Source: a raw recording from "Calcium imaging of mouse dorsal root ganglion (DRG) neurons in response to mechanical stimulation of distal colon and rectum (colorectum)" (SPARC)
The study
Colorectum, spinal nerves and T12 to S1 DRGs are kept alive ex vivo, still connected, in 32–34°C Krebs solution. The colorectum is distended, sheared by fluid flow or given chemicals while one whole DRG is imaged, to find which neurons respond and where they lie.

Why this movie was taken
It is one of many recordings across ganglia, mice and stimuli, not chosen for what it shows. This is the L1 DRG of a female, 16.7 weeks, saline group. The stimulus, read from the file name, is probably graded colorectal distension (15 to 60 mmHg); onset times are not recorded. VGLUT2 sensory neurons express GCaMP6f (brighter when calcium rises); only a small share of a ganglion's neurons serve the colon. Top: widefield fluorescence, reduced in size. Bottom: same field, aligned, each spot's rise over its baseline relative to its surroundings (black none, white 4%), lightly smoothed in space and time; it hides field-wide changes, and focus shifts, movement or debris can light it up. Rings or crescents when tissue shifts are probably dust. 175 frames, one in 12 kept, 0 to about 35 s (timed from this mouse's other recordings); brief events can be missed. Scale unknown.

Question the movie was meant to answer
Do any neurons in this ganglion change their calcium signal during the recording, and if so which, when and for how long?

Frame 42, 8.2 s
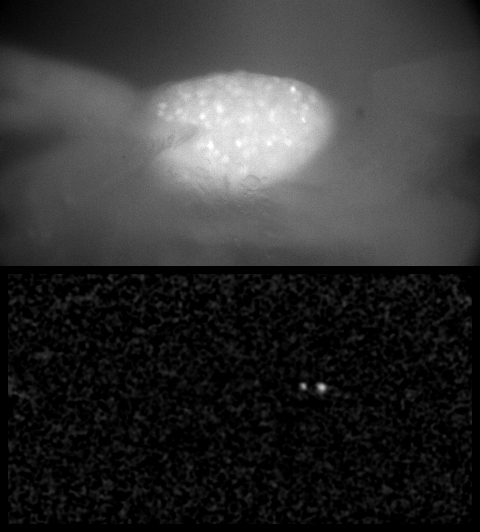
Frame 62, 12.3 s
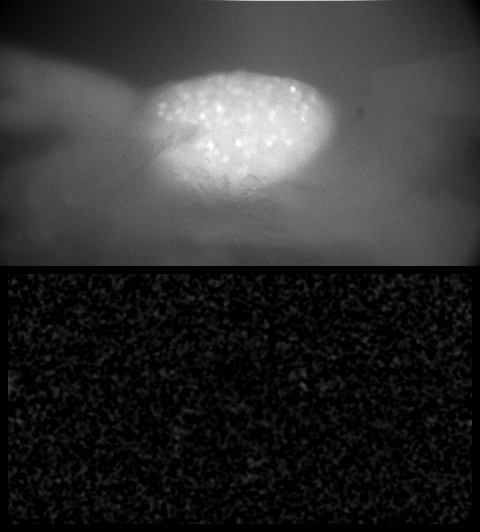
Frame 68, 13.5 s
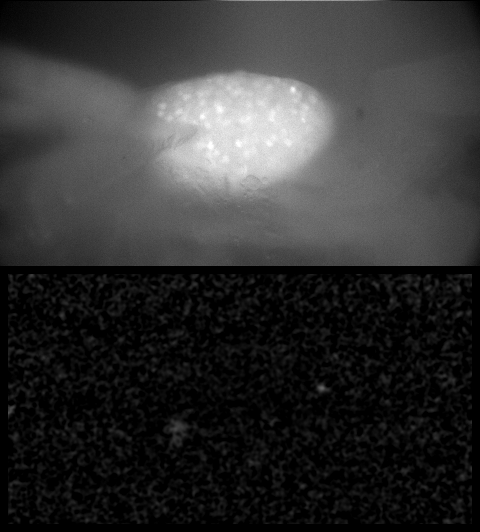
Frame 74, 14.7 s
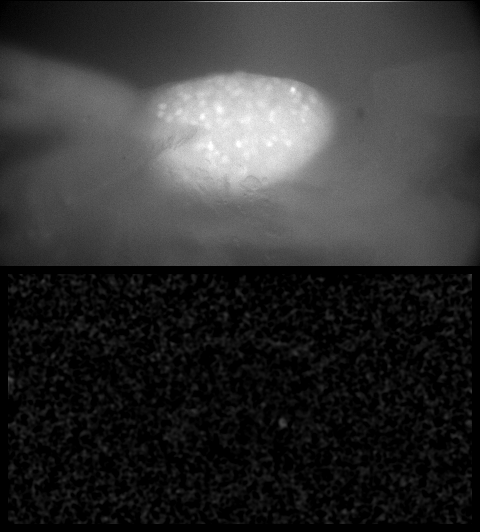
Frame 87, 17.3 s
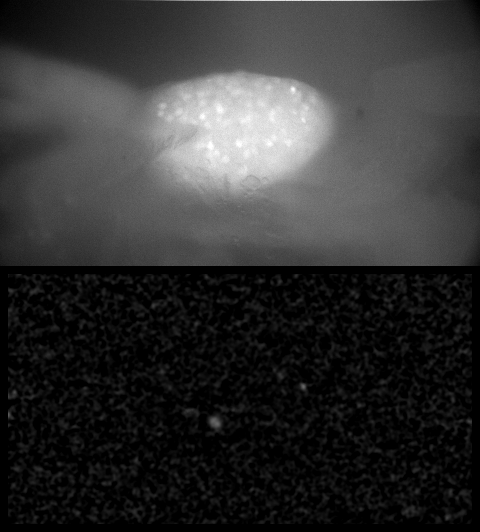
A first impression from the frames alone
The far-edge neuron's two responses fall where extrapolated earlier pressure steps would be, yet it is silent during the two strongest shifts. Seen: the preparation shifts at about 18.7-23.5 s and 25.1-30.2 s, so onsets are about 6.4 s apart. The far-edge neuron rises at about 6.4 s (lasting about 5 s) and again, more weakly, at about 12.7 s (about 2 s). Those onsets are about 6.3 s apart. Inference: running the shift period backward puts earlier, weaker steps near 5.9-10.9 s and 12.3-17.2 s, so both rises start roughly 0.5 s into a predicted step and the first lasts about one step. A bright strip at the upper field border, as a small realignment would leave, also seems to grow from about 12 s, though it may be drift. If the grid is right, this cell answered the two low pressures with shrinking responses and then failed at the higher ones, the reverse of ordinary graded coding. Desensitised endings, spike-conduction failure or rapid adaptation could do this. Two matches are few, and this site also rises under shear, so chance or spontaneous bouts remain serious alternatives. The notes treated the early steps as undatable.

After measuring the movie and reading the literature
A nerve cell went quiet as gut pressure rose
One sensory nerve cell brightened around the first, probably gentlest, stretch of the gut, less in the second and not measurably in the two strongest, but with one cell and one clear recording nobody can yet say whether it tired, prefers gentle stretch, or fired by coincidence.

What cannot be tested comes first. Pressure was not logged and appears to rise with time, so a cell that tires and a cell that prefers gentle stretch look the same. There is one clear series from one cell, and the only other distension recording of this ganglion agrees only in part.

The first reader guessed that a neuron at the ganglion's far edge answered two early, invisible pressure steps and then fell silent. The timing guess holds. The ganglion moves four times, each time further, from about 6.2, 12.3, 18.7 and 25.1 s, matching the published protocol of four 5-s steps. One clue, a strip growing at the top border, was sensor glow.

The cell's behaviour is also real. A round spot at (321,121) rises 4.0% in step 1 and 2.1% early in step 2, then reads zero in steps 3 and 4. A sustained response above about a quarter of the first would have been seen. Nearby somata stay in focus, and larger movements produce nothing at this spot, so movement is an unlikely cause. The rises are present in the re-aligned top panel without temporal smoothing, so the lower panel did not create them; blur could still merge two cells.

Three results count against a stimulus response. The first rise is fitted at 5.2 to 6.0 s, before the movement at 6.2 s, although its steep part follows it. In the second distension recording, where the cell is probably out of focus, the first-step rise is significant (p=0.002) but best matched at a 2.5-s delay instead of 0.7 s, and the second step is not resolved. In a shear recording of the same plane the cell starts bright and quietens by 5 s, probably before flow.

Adaptation of a low-threshold afferent is therefore only slightly ahead, about 45%, of coincident spontaneous bouts, about 40%. The circular-shift test gives p=0.011, but a rough allowance for choosing among eight sites brings the three-event test to about 0.05.

The nearest result I opened, PMC4220011, reports partial run-down of colonic afferents over repeated strong distensions minutes apart. What would be new is one soma going silent within four rising steps. By contrast, a T13 spot in another mouse climbs with each clear step, the ordinary graded pattern. The published classes need responses at all pressures or at the high ones, so this cell fits none of them, but one cell is a lead, not a class. Descending and shuffled steps in this plane, with a no-stimulus run, would decide.

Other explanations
1) Spontaneous bouts meeting two step onsets by chance: about 40%. For: lyr2_3, same focal plane (field correlation 0.99), starts at about 5% and decays by 5 s, before flow would start if timed like lyr1_3, where tissue pulses begin near 6 s, although carry-over from an earlier stimulus is possible; first onset may precede step 1; the lyr1_2 rise is late; other sites here are active before stimulation. Against: circular-shift p=0.011; three rises randomly placed in the two distension movies all fall within 1.6 s of a step with p=0.006, about 0.05 allowing for 8 candidate sites. These are post hoc, depend on the window, and treat lyr1_2's rise as falling inside it, which its late onset makes doubtful.
2) Inverse coding, active at low pressure and suppressed at high: about 8%. For: falling sequence in main. Against: order and pressure confounded; no second such cell found; lyr1_2 does not show it.
3) Spike-conduction failure: about 4%. Untestable here.
4) Movement, focus, debris or processing artefact: about 3%. For: timing near movements; the first movement is sub-pixel. Against: round spot at identical coordinates in step 1, the second rise and lyr2_3; 0 of 400 control sites rise like it in step 1; larger movements produce nothing there; contrast nearly constant.

Could the display have produced it? The rises appear in the top panel, re-aligned and unsmoothed in time by me, so the lower panel's smoothing and contrast did not create them. Background normalisation can shift slow baselines but not make a local round spot. Reduced size and widefield blur could merge neighbouring or overlying cells at one spot, so 'one cell' is an assumption. Keeping one frame in 12 could miss brief spikes in steps 3-4, so the silence concerns sustained signal.

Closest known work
Nearest: PMC4220011 (opened at search passages). Mouse colonic splanchnic afferents; whole-nerve peaks shrink over repeated 80 mmHg, 60-s distensions about 10 min apart, then stabilise; more run-down without NaV1.9. Same: decline with repetition. Differs: constant pressure, minutes, whole nerve, partial. Left as new: a single soma's decline to silence over four rising steps in 25 s, if it is stimulus-driven.
PMC6513768 (opened in part): same group, lumbosacral GCaMP6f, 5-s ascending steps, same four classes, no low-pressure-only class. Differs: L5-S1.
PMC7991386 (opened in part): method and classes as above.
PMC13254814 (opened at passages): bladder preprint; linear, plateauing and high-threshold types, plus rare constitutively firing units inhibited by noxious stimuli. Differs: bladder; that rare class fires at rest.
PMC11017743 (opened at passages): spontaneous DRG transients in inflamed mice, blocked by lidocaine; supports the spontaneous rival. Differs: in vivo L4, inflamed paw.
PMC5511880 (abstract only): activity-dependent slowing in rat C fibres; a lead only.

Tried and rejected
Aperture and small-window traces at the reader's approximate centre (321,117), 4 px off: second rise not distinguishable; recentring on the blob recovered it. So the second rise depends on correct centring.
A 15.3-s bump off the grid in the off-centre trace: vanished on recentring (0.35, p=0.12).
Fixed-pattern registration: failed at large shifts (correlation about 0.37); border rows used.
Top strip as evidence of a step: rejected.
'Rises under shear': corrected. In lyr2_3 the signal is already high at frame 1 and decays by 5 s, with nothing later.
Second-step response in lyr1_2: 0.39 against baseline (p=0.025) but 0.00 against neighbouring gaps; not claimed. Steps 3-4 there: 0.58 and 0.49 against baseline (fractions 0.075, 0.135), 0.02 and -0.05 against gaps; uninformative.
Other low-pressure-only cells: the six brightest spots in each T13 movie; none clean. Not a census.
Not run: full-rate registration, a count over all L1 sites of step-locked onsets, any pressure log.

